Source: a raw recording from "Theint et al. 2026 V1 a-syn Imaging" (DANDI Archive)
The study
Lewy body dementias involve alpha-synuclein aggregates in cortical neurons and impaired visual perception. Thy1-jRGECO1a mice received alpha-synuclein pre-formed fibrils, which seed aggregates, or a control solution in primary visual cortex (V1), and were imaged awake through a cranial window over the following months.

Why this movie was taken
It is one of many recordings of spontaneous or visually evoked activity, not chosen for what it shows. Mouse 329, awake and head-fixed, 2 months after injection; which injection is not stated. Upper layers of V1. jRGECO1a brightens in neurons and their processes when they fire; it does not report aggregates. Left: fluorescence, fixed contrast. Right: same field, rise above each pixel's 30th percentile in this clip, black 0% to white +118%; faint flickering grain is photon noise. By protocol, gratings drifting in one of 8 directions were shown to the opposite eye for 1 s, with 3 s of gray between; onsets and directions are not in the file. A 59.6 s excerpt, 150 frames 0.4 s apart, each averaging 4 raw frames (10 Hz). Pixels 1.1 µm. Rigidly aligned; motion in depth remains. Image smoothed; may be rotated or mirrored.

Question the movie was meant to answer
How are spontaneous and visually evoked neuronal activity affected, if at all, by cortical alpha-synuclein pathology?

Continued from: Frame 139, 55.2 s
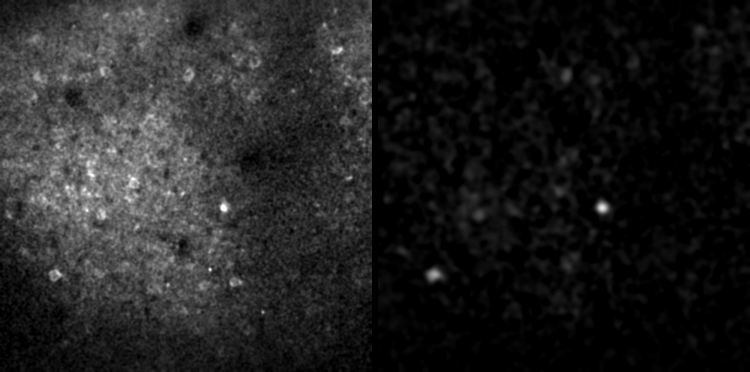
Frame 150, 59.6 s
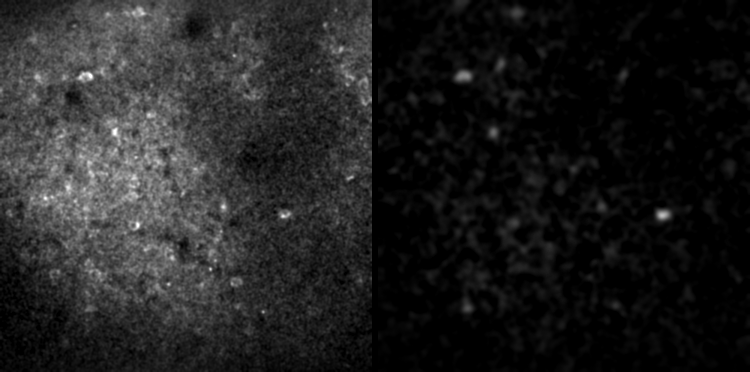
Layer 2/3 ends the clip with one scheduled recruitment followed by an off-schedule one, then sparse firing. The two neurons bright at 55.2 s had faded by 56.0 s. Neuropil rose by about 6% at 56.8–57.2 s, and at 57.2 s the upper-gap cell, the lower-patch neuron, a lower-edge cell and an upper-field soma fired, with the lower-gap neuron weakly. These are mostly cells seen at earlier recruitments, and the timing matches the 4 s schedule, so this was probably a grating response; the 54.8 s rise was the odd one out.

A second lower-patch neuron then fired from 57.6 s, peaked at 58.0 s and was a dim ring by 58.8 s. At 58.4 s neuropil rose again, by about 8%, off schedule, and the opposite-edge soma fired once more, 3.2 s after its flash at 55.2 s. Now a neuron in the sparsely labelled tissue beyond the patch has brightened in place.

The neurons that usually fire between gratings have stayed mostly quiet since about 57 s, as they were in the first five seconds, so the network's state probably shifted. Nothing here separates pathology from normal coding.

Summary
Layer 2/3 neurons integrate visual, local and arousal-related input, and inhibition keeps strong firing sparse. jRGECO1a reports the calcium that follows spikes and decays quickly, halving within about 110–180 ms after a visual response in these mice [PMC6181368]. The neuropil signal pools activity in many axons and dendrites.

Here, the network followed a 4 s rhythm that matches the grating cycle. Driven neurons and, usually, neuropil rose together near 1.2, 9.2, 13.2, 17.2, 25.2, 29.2, 33.2, 41.2, 45.2, 49.2 and 57.2 s. The slots near 5.2, 21.2, 37.2 and 53.2 s were much weaker: driven cells rose by 6–14%, against 25–47% at the others. Those slots are 16 s apart, as one poorly matched orientation would be if eight directions were shown in order. A second group of neurons did the opposite, firing in the gaps and falling to baseline at every slot from about 9 s to 53 s.

Other neuropil rises, at 2.4–4.0, 54.8 and 58.4 s, were off schedule and recruited different cells, such as one patch-edge soma, while the gap-firing group was mostly quiet. They probably reflect arousal or movement. The tissue's fixed structure stayed equally sharp throughout, so cells that came and went were changing activity, with no sign of depth movement large enough to explain it.

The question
The movie does not say how pathology affects activity. The injection given to this mouse is not stated, aggregates are invisible, and there is no control or pre-injection recording, so no feature can be called pathological or normal.

It does show that, at two months, this tissue still responds to what is almost certainly the grating. Of the 80 most variable sites, 37 kept time with the 4 s cycle, about half during the response and half between. None of 80 did in a clip of the same mouse facing a black screen a month later, which argues against an imaging rhythm; 5 of 80 did under gratings that month. That difference cannot be read as progression, because field, contrast and arousal may differ.

Evoked and spontaneous firing can therefore be partly separated here by timing, but onsets and directions remain inferred. An answer needs stimulus times, injection identity, behaviour records and many animals.

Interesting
1. The lower-gap neuron fires at 11 of 15 slots and at none of the four weak ones, sometimes continuing for a second or more afterwards (18.4, 31.2 s). It is probably broadly tuned rather than simply hyperexcitable. I am confident of the pattern, less of the cause. Known stimulus directions, tuning over sessions and staining for phosphorylated synuclein would test it.

2. About half of the rhythmic cells are suppressed when the others respond (outer-edge and far-margin cells, 37.2 s). Stimulus-inactivated neurons are known in awake mouse visual cortex and may be inhibited selectively [PMC11015011]; a response to the return of gray is an alternative. Confidence in the two groups is high, in the mechanism low. Varying gray duration and imaging interneurons would help, and comparing the two groups between fibril and control mice could reveal altered inhibition.

3. Tiny bright spots in the lower patch persist with little change (0.0–59.6 s) and do not follow the neuropil. They could be lysosomal indicator, known for jRGECO1a [PMC4846379, PMC6181368], lipofuscin, or processes running in depth; they are not evidence of aggregates. Their persistence is fairly certain, their identity is not. Depth stacks, emission spectra and LAMP1 staining could distinguish these.

